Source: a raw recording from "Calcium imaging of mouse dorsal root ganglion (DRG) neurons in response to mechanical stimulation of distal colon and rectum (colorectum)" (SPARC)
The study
The authors record calcium signals in mouse dorsal root ganglia (DRG) still connected to the colorectum ex vivo, stimulating the colorectum by distension, mucosal shear and then chemicals, to characterize its sensory neurons and locate them among ganglia.

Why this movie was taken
It is one of many recordings across ganglia and stimuli, not chosen for what it shows. It films the L5 DRG of a male mouse (20.8 weeks, zymosan group). The file name indicates mucosal shear, fluid flow along the colorectal lining; "Lyr2" is unexplained, possibly a focal layer. VGLUT2 sensory neurons express GCaMP6f (brighter when calcium rises); widefield. Only a small share of the neurons serve the colon. Top: fluorescence, reduced in size. Bottom: same field, aligned and lightly smoothed, showing local rise over baseline relative to surroundings (black none, white 4%); it hides field-wide changes, and movement, focus shifts or debris can light it up. 175 frames, 0 to 34.8 s, one kept in 12, so brief events can be missed. Stimulus onset and scale are not recorded.

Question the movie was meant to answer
Do any neurons in this ganglion change calcium during mucosal shear, and if so which and when?

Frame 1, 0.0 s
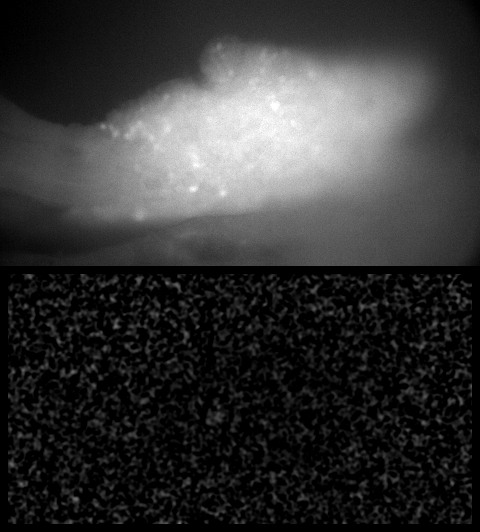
This ganglion houses the cell bodies of L5 sensory neurons. Each is pseudounipolar: one axon branch runs to the periphery, here to the colorectum for only a few of them, and the other runs to the spinal cord. When fluid shears the mucosa, mechanically gated channels in sensitive endings can depolarise them and trigger spikes. From other work, spikes that reach the soma open voltage-gated calcium channels, and GCaMP6f brightens within a fraction of a second, then fades over roughly a second as calcium is cleared. A flash in a soma would therefore report firing that probably began in the gut wall. The mouse is in the zymosan group, where inflammation may have sensitised endings, though one recording cannot test that.

At this moment the ganglion appears quiet. Rounded somata crowd its surface and edge, tapering into a nerve or root at one end. The few brightest cells need not be active, since steady brightness also reflects indicator level, resting calcium, cell health and focal depth. The local-rise map shows fine noise inside and outside the tissue, with one faint patch mid-ganglion, barely above noise and too weak to call a response. Neurons deeper in the hazy bulk could be missed.

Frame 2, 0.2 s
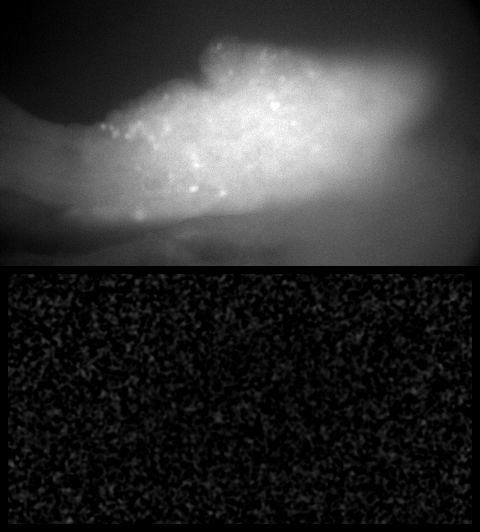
No neuron shows a convincing calcium rise over these 0.2 s. GCaMP6f brightens quickly enough that a burst of spikes reaching a soma could have begun to show in this interval, yet the same somata keep about the same brightness and no new cell-sized spot stands out in the local-rise map. Either the shear has not started, or it has not yet driven any colorectal neuron visible here hard enough to detect.

The faint mid-ganglion patch has dimmed and is now barely separable from the noise. It could be the tail of a small calcium transient that began before the recording, in a neuron lying out of focus, but a chance fluctuation explains it equally well. The speckle weakened over the whole field, outside the tissue too, so that general dimming is measurement noise rather than neurons clearing calcium.

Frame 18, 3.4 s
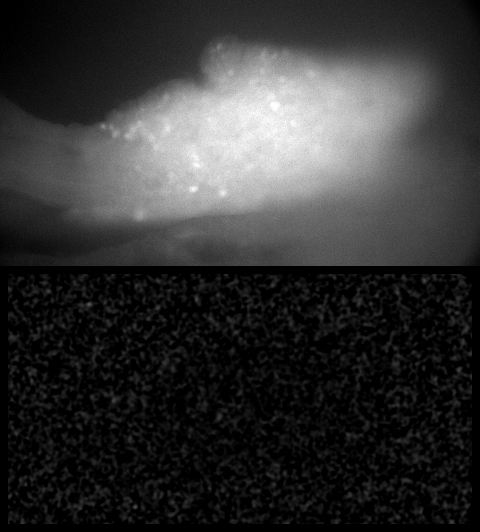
The ganglion stays quiet for another three seconds, with no soma showing a discrete burst. This silence says more than the first 0.2 s did. A spike burst in a visible colorectal neuron should leave its soma bright for several successive frames, whereas most of the local-rise map holds only specks that change place from moment to moment, on and off the tissue. In a similar ex vivo preparation, one spike raised GCaMP6f by more than 3% in recorded somata [PMC6513768], so well-focused cells are probably not firing at all. Haze could still hide deeper ones.

The faint mid-ganglion patch keeps its place, on one small soma, and fades only slightly, so chance is now the less likely cause. Its slow decline of under 1% is unlike a spike transient; it could be calcium recovering from earlier activity, or slow focus drift. The brightest somata, near the nerve and along the ganglion's edge, hold steady to within about 1%. They are therefore not showing discrete bursts; strong indicator expression or raised resting calcium, perhaps in stressed cells, probably explains them. Nothing yet shows that shear has begun, so this silence cannot be called insensitivity.

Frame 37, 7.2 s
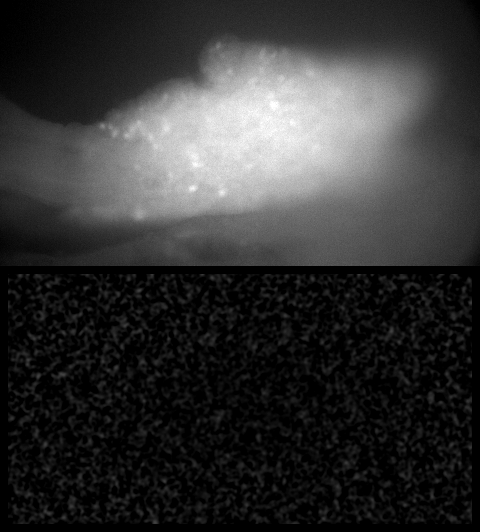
The ganglion is nudged out of place from about 4.4 s, probably because flow has started in the attached colorectum, yet no soma answers with a calcium burst by 7.2 s. The tissue creeps by a small fraction of a soma's width and softens slightly in focus over about two seconds, then stays displaced. In another recording of this ganglion the tissue moves in steps of about 5 s, matching the distension protocol used for this preparation [PMC6513768], and other shear recordings begin to move at a similar time. Movement is therefore a plausible, indirect mark of the stimulus.

If so, the first three seconds of shear drive no strong discharge in any neuron in focus. A faint patch near the blurred margin at about 4.0 s was gone by 4.6 s and does not count as a response.

The quiet before the shift also bears on ongoing firing. Inflammation can make some afferents spontaneously active, but even in this zymosan-group animal no focused neuron shows spontaneous bursts, though few of these cells serve the colon. Steady low-rate firing could still hide, because it would hold calcium at a plateau that becomes part of the baseline.

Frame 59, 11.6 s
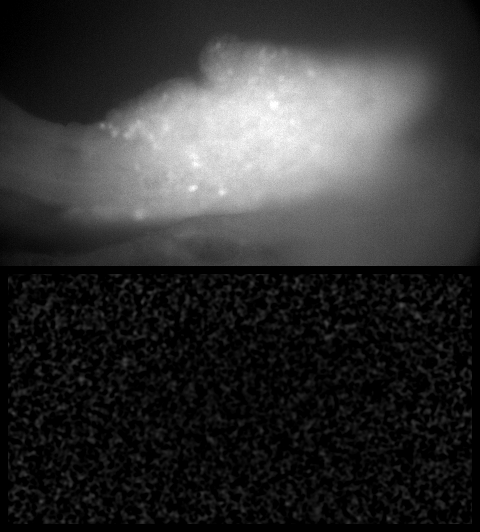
Most of the ganglion remains quiet through 11.6 s, but an unresolved neuron at its blurred lower margin may have fired briefly near 9 s. A faint, diffuse rise of about 0.5 to 0.8% lasts roughly a second there, from 8.8 to 9.8 s, then vanishes. It barely exceeds the speckle, so on its own it would not count. However, other recordings of this ganglion, with both shear and distension, show a cell at this site giving repeated, much brighter transients, so a weak burst seen through haze is a reasonable guess.

The bright somata near the nerve and along the ganglion's edge keep their usual brightness, so they still show no sign of discrete bursting. The tissue holds its displaced position, as it would if flow were continuing. The silence of the focused somata therefore argues against a sustained shear-driven discharge in any of them. It does not rule out weak firing in deeper cells, whose calcium rise would appear as a much smaller percentage once out-of-focus light is added to their baseline.

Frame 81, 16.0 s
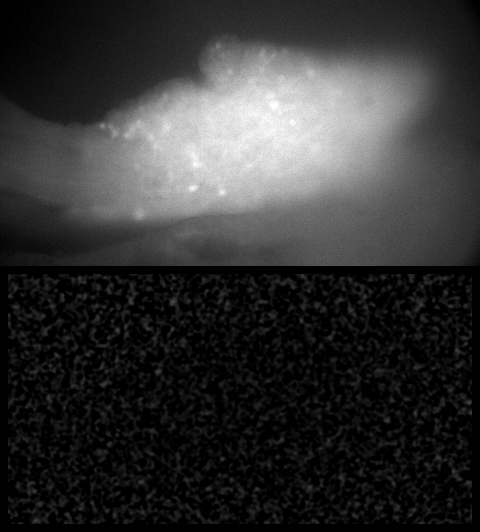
The ganglion is silent from 11.6 to 16.0 s: no soma in view shows a calcium burst that holds its place in the local-rise map. A small soma near the middle of the ganglion looks slightly more distinct than at 11.6 s, but the map shows no clear matching rise there, so a slight change in focus or noise explains it better than firing.

The ganglion is still held in the displaced position it took up after 4.4 s, so shear has probably been flowing for more than ten seconds. In that time it has not recruited a detectable burst in any focused neuron. That would be unsurprising at this level. In an earlier survey of this kind of preparation, only 7 of 791 colorectal neurons lay in L5, and all seven responded to strong distension rather than to shear [PMC6513768]. Mucosal afferents, the class that answers shear alone, were found in L6 and S1. The few colon-projecting neurons here may simply be of the wrong class. The flow itself remains inferred from movement, not recorded.

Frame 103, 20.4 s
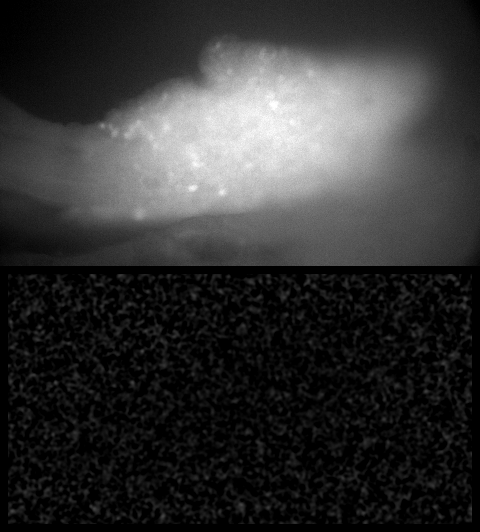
An unresolved neuron at the ganglion's blurred lower margin probably fires briefly at about 17.4 s, while the focused somata stay silent through 20.4 s. The rise is faint and diffuse, just under 1%. It is absent at 16.8 s, peaks at 17.4 s and has nearly gone by 18.0 s, the quick rise and fall expected of GCaMP6f after a few spikes. It lies close to where a weaker rise appeared near 9 s. No soma can be resolved there, but other recordings of this ganglion show a cell at this place firing repeatedly under distension as well as shear, which makes a drifting particle or chance noise less likely.

This cell's firing in those recordings is irregular and sometimes starts before any tissue movement, so it may be spontaneously active, and a transient here need not be an answer to shear. The clearly resolved somata near the nerve and along the upper edge keep their brightness, so no shared burst has recruited them. That also gives no sign of synchronous firing among neighbouring somata, which in other work can become coupled through their satellite glia during inflammation.

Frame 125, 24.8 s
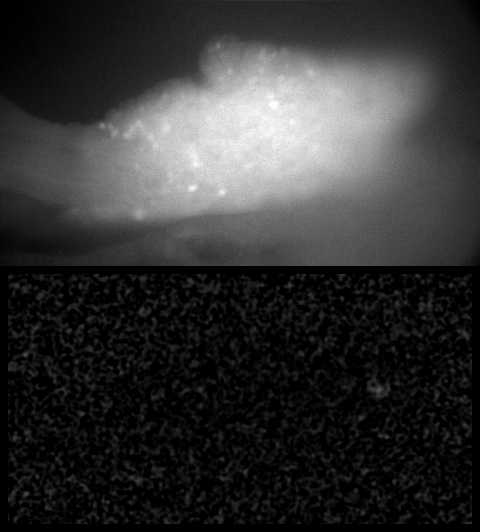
A neuron near the far, blurred end of the ganglion, away from the nerve, has probably begun firing; this is the strongest calcium rise so far. A small transient of about 0.6% comes first, from about 20.6 to 21.6 s, and falls most of the way back by 22.6 s. At 23.2 to 23.6 s the same site steps up to about 1% and stays raised at 24.8 s. A weak transient followed by a lasting rise is what a neuron might show if a few spikes preceded steadier firing.

No soma can be resolved there. The rise spreads wider than a sharply focused cell, as it would if a deeper neuron's light were blurred, and the surrounding haze means calcium inside the cell may have risen much more. Persistence for over a second suggests repeated spikes adding calcium faster than it is cleared, though slow clearance after one burst could look similar. Tissue movement is a poor explanation, because the ganglion keeps its position while the signal steps up in under half a second.

The focused somata stay silent, so any activation is selective. If the displacement after 4.4 s marks the start of shear, this neuron begins about 16 to 19 s into the flow. That is late for a direct response of a mucosal ending, so delayed recruitment or spontaneous firing is at least as likely.

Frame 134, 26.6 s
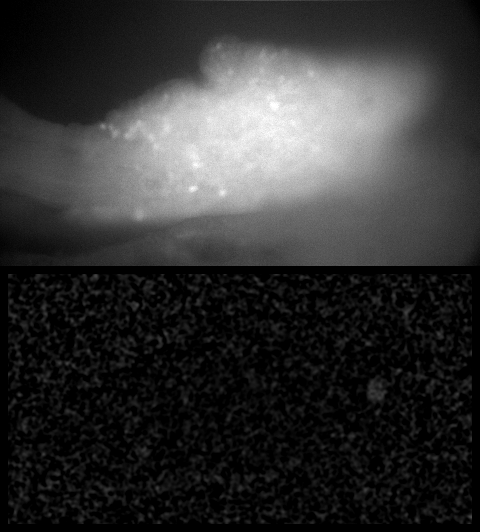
The neuron at the far end of the ganglion is holding its calcium up, which makes continued firing likelier than a single brief burst. The local rise stays in the same place at every moment from 24.8 to 26.6 s, over three seconds since its main step. It wavers near 1%, with no clear climb or lasting decay. Such a plateau would arise if repeated spikes let calcium in about as fast as pumps and mitochondria remove it, although slow clearance from a large soma could prolong one burst.

At about 26.4 s the whole ganglion springs most of the way back and its focus sharpens, probably because the flow through the colorectum has stopped. The patch neither vanishes nor jumps as this happens, and its outline is a rounded disc, as light from one soma out of focus would be. A rise produced by displacement or focus should have changed with this larger movement, so a calcium origin gains weight.

No focused neuron joins in, so the activity is still selective. If flow has indeed ended, a slowly adapting ending driven directly by shear should soon fall silent and let calcium decline; spontaneous or outlasting discharge would not.

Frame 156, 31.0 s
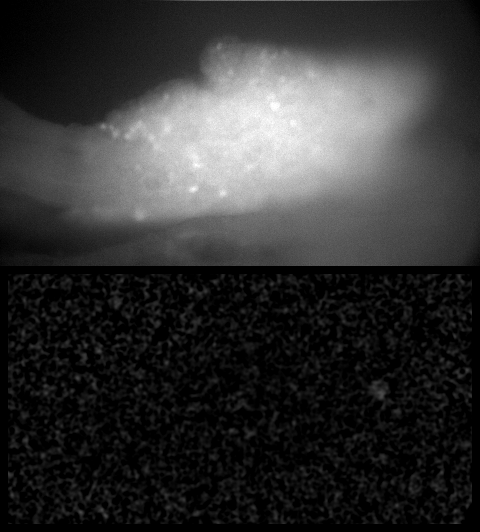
The neuron at the far end of the ganglion is still holding its calcium up, more than seven seconds after its main step, so repeated firing now looks likelier than slow recovery from one burst. The local rise stays at the same site throughout, near 1%, with small waves but no clear decay. A single burst's calcium would usually have begun to fall by now as pumps and mitochondria cleared it, although after a large load, mitochondria can release calcium slowly and prolong a low plateau.

The plateau also outlasts the ganglion's return at 26.4 s by more than four seconds. If that return marks the end of shear, the discharge no longer needs the stimulus. That argues against a mucosal ending simply following the flow and favours spontaneous firing or an afterdischarge, perhaps in a sensitised neuron. Speckle makes the patch look uneven in single moments, but over several moments it remains one rounded disc.

The cell at the lower margin may add brief, weak transients near 26.9 and 30.3 s, both close to the noise. A small soma near mid-ganglion is slowly becoming more distinct in the local-rise map, by a few tenths of a percent over many seconds, which fits slow drift in focus or resting calcium rather than a burst.

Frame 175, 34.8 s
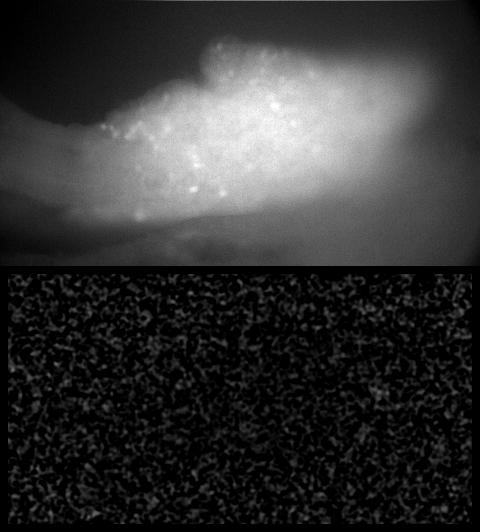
The neuron at the far end of the ganglion keeps its calcium raised to the end of the recording, about 11 s after its main step. The patch holds its site near 1%, dips briefly around 33.8 s and recovers. At 34.8 s stronger speckle over the whole field breaks up its outline, but its average brightness is unchanged, so there is no sign that the cell has cleared its calcium or stopped firing.

A plateau this long fits sustained firing better than one burst, although slow mitochondrial release could mimic it. A focus shift is now unlikely: the rise began while the tissue was still and did not change when the ganglion moved back at 26.4 s. It has outlasted that return by more than eight seconds. If the ganglion's displacement marks the period of flow, the neuron began late in the shear and continued long after it, which suits spontaneous firing or a lasting discharge better than direct mucosal drive.

The focused somata end as they began, without bursts. A small mid-ganglion soma has gained just under 1% over the whole recording while another has lost about as much. Such slow, opposite drifts probably reflect focus more than firing. The silence of the others still does not prove insensitivity.

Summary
Sensory neurons with somata in this L5 ganglion carry signals from the periphery to the spinal cord, a few of them from the colorectum. Shear can open mechanically gated channels in sensitive mucosal endings. The resulting spikes travel along the axon and, when they enter the soma, open voltage-gated calcium channels, so GCaMP6f brightens there.

From about 4.4 to 26.4 s the whole ganglion is slightly displaced. Other shear recordings move over a similar period, and a distension recording of this ganglion moves in pressure-like steps, so this probably marks the flow. During it, the focused somata show no bursts. An unresolved cell at the lower margin probably fires briefly at 17.4 s, and perhaps near 9 s. Near the blurred end away from the nerve, a small transient at 20.6 to 21.6 s precedes a step to about 1% at 23.2 to 23.6 s. This rounded patch holds its place to 34.8 s and does not change when the ganglion moves back. The best reading is one out-of-focus neuron, or a few neighbours, firing repeatedly while calcium entry roughly balances clearance.

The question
Partly answered. One candidate neuron, at the far end of the ganglion, very probably raised its calcium from about 23.4 s to the end, after a small transient near 21 s. The comparison of 16.0 s (nothing there) with 26.6 s (a rounded patch) shows it best. Its fixed place, and the lack of any matching tissue movement, argue against noise and focus, but no soma can be resolved, so a single cell is not confirmed. A second, weaker candidate at the lower margin fires briefly at 17.4 s; a cell at that site is repeatedly active in other recordings of this ganglion.

Neither is clearly a shear response. If the displacement marks the flow, the main rise begins about 19 s into it and outlasts it by over eight seconds. The far-end site shows no such rise in the three other recordings of this ganglion that were compared, one with shear and two with distension. An earlier survey found almost no colorectal neurons in L5 and none there that answered shear [PMC6513768]. The silent neurons are not proved insensitive, because weak, brief, deep or field-wide changes could be missed.

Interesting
1. The far-end candidate's calcium forms a plateau of about 11 s that survives the probable end of flow. This could mean spontaneous firing, an afterdischarge in a sensitised neuron or slow mitochondrial release; a slowly adapting ending following the shear fits less well. The patch is wider than the focused bright somata, so blur from a deep cell or coupled neighbours is possible. Confidence is moderate that calcium rose, low for the cause. Repeated, timed shear would test the link to the stimulus; silencing the nerve with lidocaine during the plateau, an approach that has revealed spontaneous firing in other ganglia [PMC11017743], would test whether it needs incoming spikes; refocusing would count the cells.

2. The cell at the lower margin is weak here but flashes often in other recordings of this ganglion, both with shear and with distension, and sometimes before the tissue moves. Ongoing spontaneous activity, perhaps promoted by inflammation, is likeliest. Confidence is moderate that it is a neuron and low for the cause. A long recording without stimulation, at its own focal depth, would settle this.

3. Several somata near the nerve and edge stay bright without flashing, apart from changes of 1 to 2% at most that largely follow tissue shift and focus. They may express much GCaMP6f or be stressed with high resting calcium. Their steadiness is fairly certain, its cause is not. High potassium would test whether they can respond, calcium-free solution with ionomycin would estimate resting calcium, and ATF3 staining would reveal injury.

